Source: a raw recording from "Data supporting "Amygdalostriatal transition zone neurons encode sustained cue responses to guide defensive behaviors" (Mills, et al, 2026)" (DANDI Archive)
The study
The authors image Drd1a- or Drd2-expressing neurons of the amygdalostriatal transition zone (ASt), between the amygdala and the tail of the striatum, in freely moving mice, to ask how they represent reward and threat cues and how this relates to defensive behaviour.

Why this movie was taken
It is one of many trials collected across mice, tones and unpaired controls, not chosen for its content. Male Drd1a-Cre mouse 6915, trained on one reward tone and one shock tone, hears the shock tone (imaged trial 5 of 31). One-photon head-mounted Miniscope; the calcium indicator (unnamed) brightens when a neuron is active. Left: fluorescence, mostly out-of-focus glow. Right: local change from each pixel's baseline (30th percentile of the clip), smoothed over space and 3 frames, diffuse background subtracted; active cells would be bright spots, paired light/dark edges are residual motion. Clip 0 to 21.08 s, 159 frames, about 0.13 s apart, each averaging 2 raw frames; motion-corrected by the authors. Tone from 8.8 s, nominally 10 s; shock delivery not logged. Reward port: 1.1–1.5, 8.0–9.2, 11.8–12.5 s. Tracked body speed is highest from about 18 to 20 s. Scale not recorded.

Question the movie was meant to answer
Does local fluorescence change around the tone or the mouse's movements, and if so where, when and for how long?

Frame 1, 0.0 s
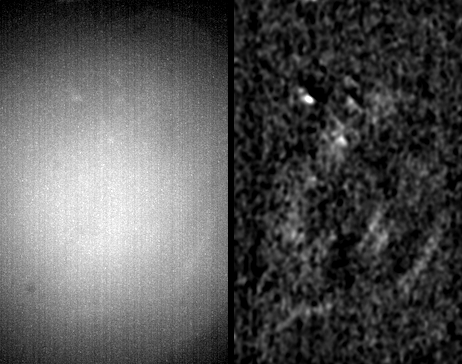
The tissue is the amygdalostriatal transition zone, a strip of striatum-like tissue beside the amygdala. Mouse 6915 is a Drd1a-Cre male, so the calcium indicator should sit mainly in D1-receptor neurons, which in striatum are GABAergic spiny projection cells. In other striatal regions such cells rest at a very negative potential and fire sparsely until convergent cortical, thalamic or amygdalar input pushes them to threshold. Spikes then let calcium in, and the indicator brightens within a fraction of a second and fades over roughly a second. Dopamine acting through D1 receptors makes the cells more responsive to such input. The shock tone at 8.8 s will test whether a learned threat cue recruits them, and whether movement does.

Now, before the tone, most of the population shows no distinct activity. Raw fluorescence is a broad glow, probably summed from out-of-focus cells and neuropil. Against baseline, one compact spot stands out, but a dark patch flanks it, so displaced tissue may explain it as well as firing. A second, weaker spot deeper in the field has no clear dark partner and could be an active soma. The faint oblique streaks are more likely shifted vessel or tissue edges. A single frame cannot separate these, since calcium transients must be recognised by their rise and decay.

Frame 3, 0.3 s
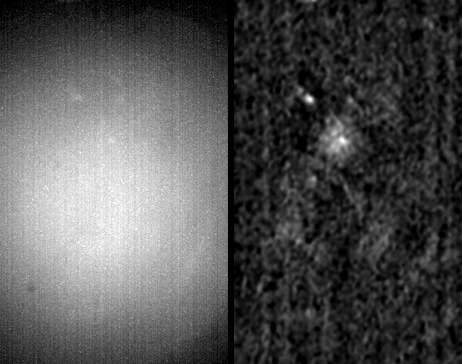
At least one D1 neuron, or a small group, is probably firing well before the tone. The weaker spot from the first frame has gained a broad, rounded halo within 0.3 s, while its compact core stays in place and no matching dark partner appears. Displaced tissue would not readily brighten a whole rounded patch, so a calcium rise is the better reading. The core may be a soma near focus. The halo is probably scattered light from it or a deeper active cell, perhaps with dendrites or neuropil contributing. Smoothing over three frames blurs the true onset.

This activity cannot be a response to the tone. It could be spontaneous or linked to approaching the reward port, which the mouse reaches at 1.1 s, but one event cannot decide. The compact spot beside the dark patch dims slightly, and the oblique streaks fade, which fits tissue settling back. The rest of the population shows no clear recruitment.

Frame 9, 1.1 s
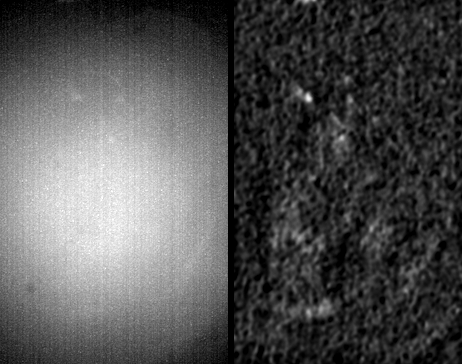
The firing of the D1 neuron or small group near the middle of the upper field has probably stopped, and its calcium is being cleared. Its halo shrinks and dims progressively over about 0.8 s, leaving a faint core in the same place. Pumps and exchangers removing calcium, together with slow indicator unbinding, would give such a decay. This strengthens the earlier reading of a calcium transient.

As it fades, a diffuse patch on one side of the lower field brightens, peaks around 0.7 to 0.8 s and then weakens, while a narrow band farther down is still strengthening at 1.1 s. These could be other, deeper cells or neuropil becoming active in turn. The evidence is weaker, because a dark area lies beside the patch and fine streaks return across the tissue, suggesting brain motion as the mouse reaches the port. The compact upper spot dims and recovers with those streaks, so displacement remains its likelier cause.

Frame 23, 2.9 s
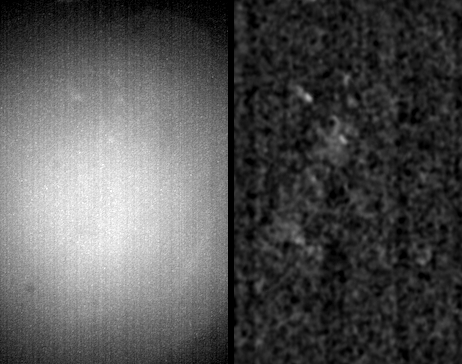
The brain probably shifts while the mouse is at the port and for about a second afterwards, then settles, while the D1 neuron or small group in the middle of the upper field may fire again weakly. The compact upper spot, a long oblique streak, the narrow lower band and a central dark patch persist with varying strength through about 2.3 to 2.7 s, then weaken or vanish together by 2.9 s. Separate neurons would rarely clear calcium in such step, so the lower band, which I suggested might be cells or neuropil, is better read as displaced tissue or vessel.

The middle neuron's halo is weak at 1.7 s, begins to regain brightness around 2.3 s and is broad again at 2.9 s, after the tissue has returned to place, which is consistent with renewed calcium entry. The diffuse raw glow of the whole tissue also rises, by about 0.6% between 2.5 and 2.9 s, so more cells or neuropil may take part, although the settling brain could change the light collected. The earlier halo had faded while the streaks and upper spot were recovering, so displacement does not explain it well. A diffuse lower-field patch fluctuates without a clear transient. Nothing here can reflect the tone.

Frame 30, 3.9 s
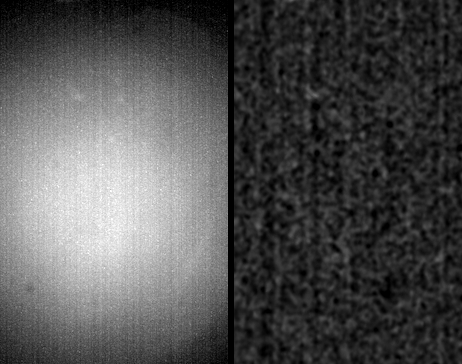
The imaged population has returned close to its baseline state, with no D1 neuron distinctly active at 3.9 s, almost five seconds before the tone. The middle halo and the diffuse lower patch persist to 3.2 s, are faint by 3.5 s and cannot be told from noise by about 3.9 s. The compact upper spot outlasts them, staying bright to 3.6 s and nearly gone by 3.9 s.

The middle halo loses about half its height in 0.6 s, much as it did after its first rise, and the whole-tissue glow declines over the same second. Spiking that stops in several cells or in shared neuropil, followed by calcium clearance, would give this common gradual fade. Small dark partners also flank the middle core and a neighbouring spot at 3.2 s, so the brain settling back, or a small change in focus, contributes and may account for part of it. The upper and middle spots remain faintly visible in raw fluorescence, so the structures themselves have not disappeared.

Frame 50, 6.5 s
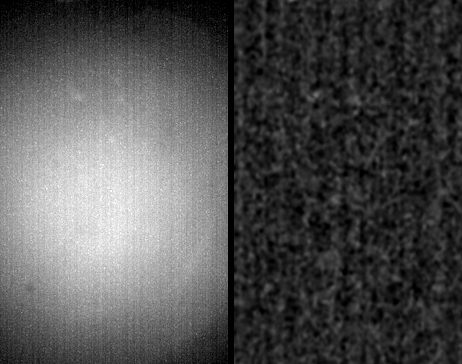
The D1 population stays quiet from 3.9 to 6.5 s, with no neuron showing a clear calcium rise and decay while the mouse is away from the port. The middle structure brightens only faintly around 4.1 to 4.3 s and does not regain its broad halo. The compact upper spot reappears from about 4.0 s on the opposite flank of its raw-fluorescence structure, is lost by 5.2 s, returns on the first flank, then drifts across again by 6.1 to 6.5 s. A spot that changes flank in this way is a fixed bright structure shifting slightly, not a cell firing on and off.

Spiny projection neurons elsewhere in striatum are often silent without strong convergent input, so quiet would be unsurprising here. Still, isolated spikes could be lost in noise, and activity shared across the tissue would be removed with the diffuse background. This stretch gives a useful pre-tone reference: a convincing tone response should exceed this flicker, stay in place and decay gradually.

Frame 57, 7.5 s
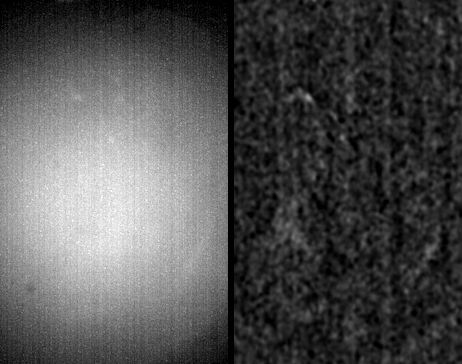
The D1 population remains quiet until about 7.3 s, then the brain probably shifts slightly as the mouse nears the port, which it enters at 8.0 s. Up to then, only the compact upper spot flickers weakly. By 7.5 s it has become a short arc, the middle core is faintly bright again beside a thin oblique light-dark line, and a diffuse patch in the lower field and a small streak across from it have appeared.

Because these separate structures change within about 0.2 s, and the upper one changes shape, a common displacement or focus shift explains them better than several neurons firing together. The diffuse patch is the least certain: it has no sharp dark partner, so deeper cells or neuropil becoming active before port entry remain possible. Whether it outlasts the streaks and decays gradually would help decide. The tone is still 1.3 s away, so it cannot be the cause.

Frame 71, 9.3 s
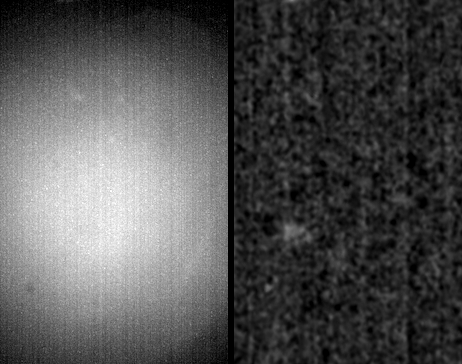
Half a second into the tone, no single D1 neuron shows a clear tone-locked response, but the tissue as a whole brightens slightly. The diffuse raw glow rises by about 0.6% between 8.9 and 9.2 s, which could be summed calcium in many out-of-focus cells and neuropil, a signal the local-change view removes. In the nearby tail of the striatum, direct-pathway neurons of threat-conditioned mice respond mainly in the first two seconds of the tone (PMC12139847). Here the rise also coincides with port exit at 9.2 s and with the brain sliding back into place, so the tone cannot be named as its cause.

While the mouse is at the port, the compact upper spot, the middle core with its dark partner, a curved streak and a dark central patch appear together. They hold to 8.7 s, weaken by 9.1 s and are almost gone at 9.3 s, as a displaced and then settling brain would produce. The lower patch behaves differently: it outlasts the streaks and is more compact at 9.3 s, which favours calcium in deeper cells or neuropil over displacement alone. It was already present at 7.5 s, so the tone did not start it, though tone-driven input could be sustaining it.

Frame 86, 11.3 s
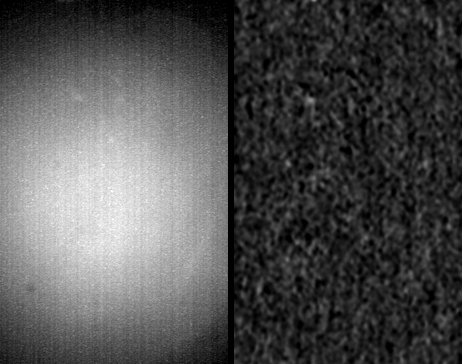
The D1 cells or neuropil beneath the lower patch, if they were active, stop firing early in the tone and clear their calcium. The patch stays in place through 9.6 s, is only a faint trace at 10.0 s and is lost between 10.4 and 10.7 s. The glow of the whole tissue falls in parallel, reaching its pre-tone level by 10.4 s, and no sideways shift accompanies either fall. A common gradual fade without displacement supports a calcium signal. Because the patch began before the tone and ends while the tone is nominally still on, it is not a sustained cue response; port exit at 9.2 s is as plausible a correlate.

A fainter, broad patch nearer the middle of the lower field is visible at 9.6 and 10.4 to 10.7 s and gone by 11.3 s. It brightened in the same way between 4 and 6.5 s, when the brain was at rest, and dims whenever the brain is displaced, so it is probably a fixed structure rather than deeper firing. The compact upper spot returns at 10.3 s on the far flank of its structure and crosses back by 11.3 s, as a displaced fixed structure would. By 2.5 s into the tone, no neuron shows convincing sustained recruitment.

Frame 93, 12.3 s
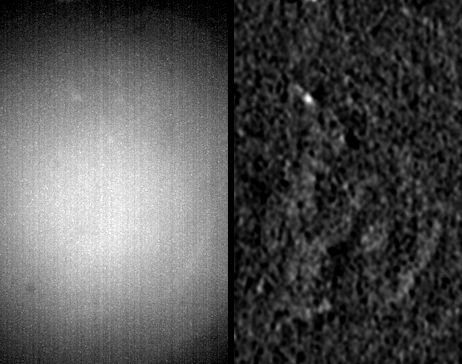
The brain probably shifts again as the mouse makes its third port visit, three seconds into the shock tone, and no D1 neuron shows a clear calcium transient. The compact upper spot strengthens from 11.5 s, just before port entry at 11.8 s, and stretches obliquely with a dark flank by 12.0 s. The middle core gains a strong dark partner by 12.3 s. These paired changes recur from the previous port visit, so a repeated head posture or licking strain explains them better than the tone, which has been on throughout.

Deeper cells or neuropil may also be active: broad, weak patches on either side of a dark central area build from about 11.7 to 12.3 s, with a faint curved band beyond them. Their slower growth would suit summed calcium, but they rise alongside the displacement, and a gradual focus shift could do the same. Whether any patch outlasts port exit at 12.5 s, as the earlier lower patch did, is the useful test.

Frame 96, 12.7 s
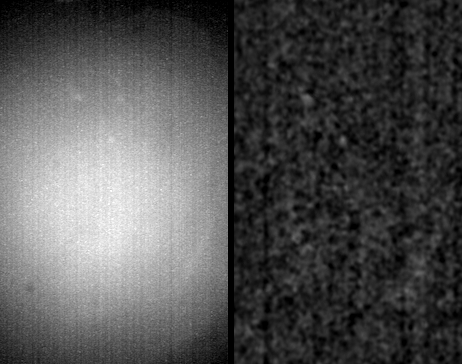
The brain settles back to its usual position as the mouse leaves the port at 12.5 s, and the middle D1 site shows no calcium transient. The compact upper spot shrinks and loses its oblique tail and dark flank. The middle core's dark partner breaks up by 12.4 s and is gone by 12.7 s, leaving a small faint core. The fine grain across the whole field also weakens abruptly, as expected if the tissue and the motion-correction offset return to baseline together.

The broad lower patches lose their edges and the dark area between them, so much of that pattern was displacement. Yet the lower site that stayed bright after the second visit is still weakly raised at 12.7 s, and the glow of the whole tissue climbs to a peak then, about 0.9% above its level at 11.9 s. Some diffuse activity in cells or neuropil around port exit is therefore possible, although the settling brain could also change the light collected. Almost four seconds into the tone, fluorescence follows port visits better than the cue.

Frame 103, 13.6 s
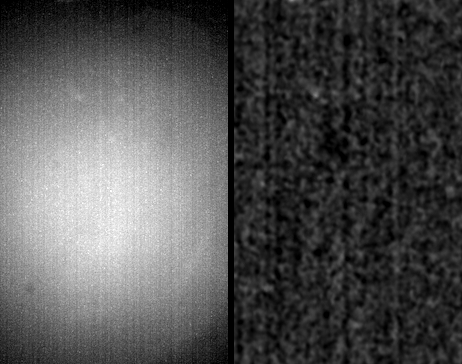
The D1 population shows no distinct firing from 12.7 to 13.6 s, nearly five seconds into the shock tone. The tissue-wide glow that peaked as the mouse left the port falls back over about 0.6 s, as diffuse calcium being cleared would, and is at baseline by 13.3 s. The last trace of the outer curved band is lost by 12.8 s, so that band was probably a moving edge. The upper spot and middle core fade out by about 12.9 s.

From 13.3 s the upper spot returns faintly on the opposite side of its raw-fluorescence structure from where it was at 12.7 s, while a dark patch appears beside the middle core. The spot took this same side from 4.0 to 5.1 s and from 10.3 to 11.1 s, each time away from the port, so the brain is probably back in a recurrent resting position rather than moving somewhere new. A neuron falling silent could also dim the area beside the core, but the two changes arrive together, which suits a small shift. Thus the tone recruits no visible cell here, though sparse spikes could be missed.

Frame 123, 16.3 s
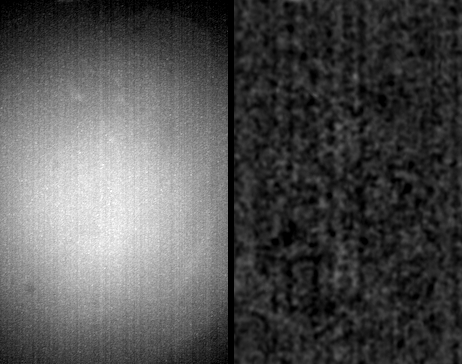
The D1 population stays without a distinct calcium transient from 13.6 to about 16.1 s, well into the shock tone. Small brain movements probably continue to about 14.5 s. The upper structure turns into a faint oblique streak at 14.0 s, then a brighter spot at 14.5 s beside a similar streak at its neighbour, while the dark patch next to the middle core weakens. All are lost by 14.9 s, too closely together for separate neurons clearing calcium. A faint rounded spot in the lower field at 14.5 s is also gone by then, so it is no secure event.

The tissue then stays near baseline. Body tracking gives almost no movement from 13.7 to 15.8 s, which would suit freezing to a threat cue, although the mouse was nearly as still between 4 and 6 s, before the tone. At 16.3 s the raw glow of the whole tissue steps up by about 0.4% and the middle site brightens slightly. Sensor columns contribute to that pattern, so weak shared activity is possible but no cell can be said to fire. Sustained strong firing in a near-focus cell looks unlikely here.

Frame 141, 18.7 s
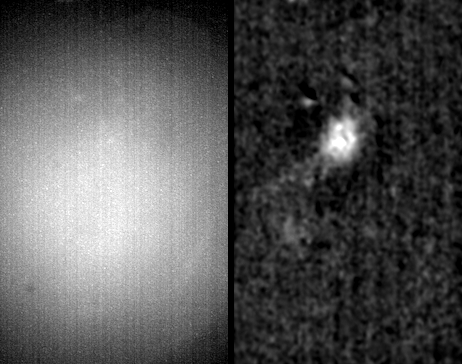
A D1 neuron, or a tight cluster of them, probably fires strongly late in the tone, within a surge of activity across the tissue. The middle structure is indistinct at 18.3 s, emerges at 18.5 s and by 18.7 s is a large, rounded patch far brighter than anything earlier. The raw glow of the whole tissue climbs with it, by about 2%, and the lower site that was bright around the second port visit brightens too. The tissue's sideways position does not measurably change, so displacement is an unlikely cause, though the upper spot's dark partner points to a small movement or focus change. The match in place with the early halo makes my first calcium reading there more credible. Before this, a weak glow and small displaced streaks at 16.3 to 16.9 s had faded.

The surge starts about 9.7 s after tone onset, after the mouse has been almost still and as its speed jumps. A shock near tone end is the best guess, though none is logged: three other shock-trained mice surge 9.7 to 9.9 s after the same cue with a burst of running, and a reward-tone and an unpaired trial do not. In the neighbouring tail of the striatum, foot shock activates direct-pathway neurons even before training (PMC12139847). Running itself could also contribute.

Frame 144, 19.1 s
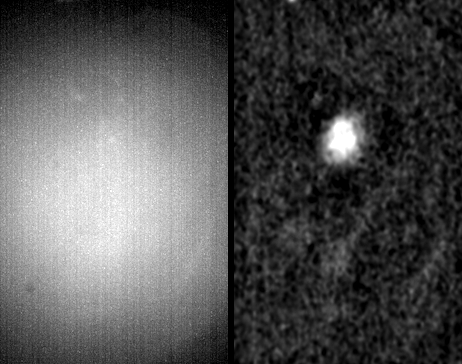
The D1 neuron or tight cluster in the middle of the upper field holds a high calcium load through the nominal tone end at 18.8 s, probably from a burst. Its signal peaks at 18.8 to 18.9 s and is only about a sixth lower by 19.1 s, staying in place while the upper spot's dark partner and the oblique band fade. The tissue's sideways position stays unchanged, so calcium is much more likely than displacement. The rounded halo is probably scattered light, so cell number cannot be judged, and the dark surround is probably a product of background subtraction.

The rest of the tissue is active more briefly. Its raw glow peaks about 2.6% above baseline at 18.8 s and halves by 19.1 s, probably summed calcium from many unresolved cells and neuropil, perhaps with a brief change in light collection as the mouse jumps. The lower patch peaks with it and has lost nearly half its height by 19.1 s, which now suggests active cells there. A second faint patch and an outer curved band emerge, as they did in earlier shifts. Because the rise preceded nominal tone end, tone offset did not start it; an unlogged shock, with the running that follows, fits best.

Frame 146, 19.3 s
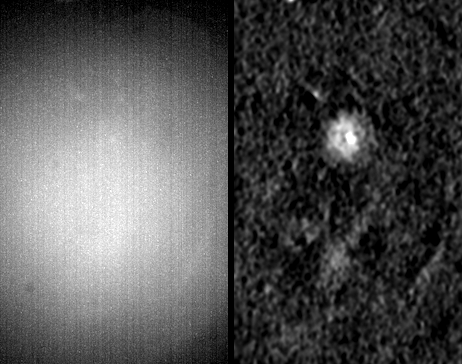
The D1 neuron or tight cluster has probably stopped or sharply slowed its burst, and its calcium is now being cleared. The rounded patch dims step by step from 19.1 to 19.3 s without leaving its place, and a broad halo is still about three quarters of its peak. This graded fall after a peak lasting a few tenths of a second fits pumps and exchangers removing calcium while the indicator slowly releases it, and it supports a real transient.

As the halo dims, a compact core stands out off-centre, matching the small bright structure in raw fluorescence. It could be a near-focus soma, with scattered light or a deeper active neighbour making the halo. But the brain also shifts sideways from 19.2 s during the fast movement: the upper spot regains a dark partner and the outer curved band sharpens beside a dark area. Displacement may therefore exaggerate the core, and that band is more likely a moving edge than deeper firing. The two lower patches now part ways. The first keeps fading with the tissue-wide glow, as calcium would, while the second, nearer the middle, still brightens as the shift begins and is better explained by displacement.

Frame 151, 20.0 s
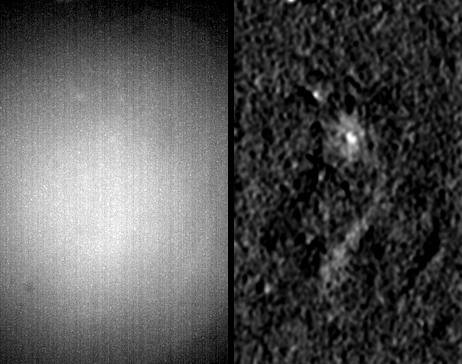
The D1 neuron or tight cluster keeps clearing calcium, with no sign of a second burst. Its halo dims steadily from 19.3 to 20.0 s without leaving its place, and about 1.1 s after the peak roughly two fifths of it remains around the bright core. This slow decline continues through fast movement and changing motion signs, which makes it the most secure calcium transient in the clip. In raw fluorescence the core and halo fall roughly in step, as one source and its scattered light would; displacement probably sharpens the core's contrast.

Elsewhere, the first lower patch completes its decay and is back at baseline by 19.9 s, so cells there were probably active only briefly, and the tissue-wide glow falls to about 0.5%. The brain remains displaced in the direction opposite to the port visits. The outer curved band turns dark by 19.6 s, confirming a moving edge, and the upper spot keeps its dark partner. From 19.7 s the second lower patch is drawn into a long oblique band with dark flanks, so I read it mostly as a displaced vessel or tissue border rather than deeper firing. A small, steady spot beyond it shows no decay and is uninterpretable.

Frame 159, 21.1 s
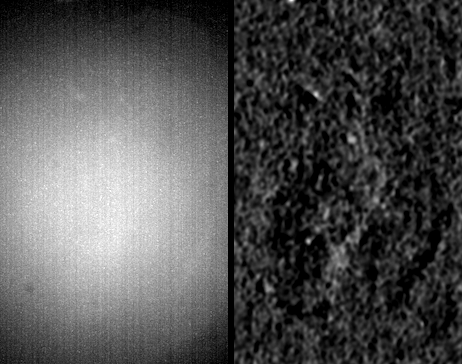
The D1 neuron or tight cluster in the middle of the upper field finishes clearing most of its calcium, with no second burst. Its halo thins through 20.5 s and is down to about a seventh of its peak by 20.9 s, two seconds after that peak. The compact core now fades too, shrinking to a small faint spot by 21.1 s, while the dark outer band and the upper spot's dark partner persist. Because the core falls while displacement remains, much of its brightness was probably calcium in a near-focus soma; the remaining spot could be residual calcium or the displaced structure itself. The tissue-wide glow has already returned to baseline by about 20.6 s, so this site holds its calcium longest.

The oblique band breaks up, but its lower patch lingers without a clear decay, as a displaced structure would. A weak, broad patch between it and the core, visible from 20.5 s, is too uncertain to call firing. Across this trial, the one strong transient began late in the tone, together with a brief tissue-wide surge and fast movement. Its timing matches surges in other shock-trained mice, so an unlogged shock is the likeliest trigger, but this single trial cannot separate shock from the running that goes with it.

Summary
D1-receptor neurons here are probably GABAergic striatal-type projection cells. Elsewhere in striatum such cells stay near-silent until convergent input makes them spike; calcium then enters, the indicator brightens, and the signal fades as calcium is pumped out. For most of this trial few cells showed distinct activity. One neuron or tight cluster in the middle of the upper field probably fired weakly at about 0.3 s, before the tone, and faded by about 1.1 s. A further weak rise at 2.3–3.2 s may have been calcium, displacement or both. Around the port visits several structures brightened and darkened together, as a shifting brain would produce. A patch in the lower field outlasted the second visit and was gone by about 10.5 s; it is probably a second active site. From about 18.5 s the whole tissue surged: raw glow rose 2.6% by 18.8 s and halved within 0.3 s, the lower site brightened and was back to baseline by 19.9 s, and the middle site peaked at 18.8–18.9 s and fell to about a seventh by 20.9 s.

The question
Yes, mainly late in the tone. The middle site produced one strong, secure transient starting about 9.7 s after tone onset and lasting just over two seconds, with a briefer lower-field and tissue-wide signal. It is near its peak at 18.7 s, and only a small spot remains at 21.1 s. The surge began with the sideways brain position unchanged, and as tracked speed jumped after near-stillness. An unlogged shock is the likeliest cause: three other shock-trained mice surge 9.7–9.9 s after this cue, each with a burst of running, whereas a reward-tone trial and an unpaired trial show no comparable surge. In the neighbouring tail of the striatum, foot shock activates direct-pathway neurons (PMC12139847). Shock and running cannot be separated here. No single cell responded convincingly to tone onset at 8.8 s; the whole tissue rose about 0.6% by 9.2 s, but port exit and a settling brain coincide. Near the port visits, local changes were mostly paired light/dark edges, as at 12.3 s, so they report displacement better than firing.

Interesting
1. The early and late rises share a site. One cell or cluster may be engaged repeatedly, by movement, arousal or shock. Confidence is high for the late event, low to moderate for the early one. Extracting this site across all 31 trials and aligning it to speed, tone, shock time and port entry, including running without shock, would test this.

2. The tissue-wide glow halved in about 0.3 s, the middle site in about 1 s. Many cells and neuropil may fire briefly while this cluster fires longer, or part of the fast glow may be a light change as the mouse jumps. Confidence is high that the timing differs, low for the reason. A calcium-insensitive reference channel, or two-photon imaging of the site, could resolve it.

3. The brain shifts in opposite directions by behaviour: sideways one way around port visits and the other after fast movement from 19.2 s, so the outer band is bright at 12.3 s but dark at 21.1 s. Head posture or licking could strain the tissue differently. Confidence is high for the shifts, low for their cause, since a similar pattern appears at 0.0 s, before port entry. Head-mounted accelerometry would test it.

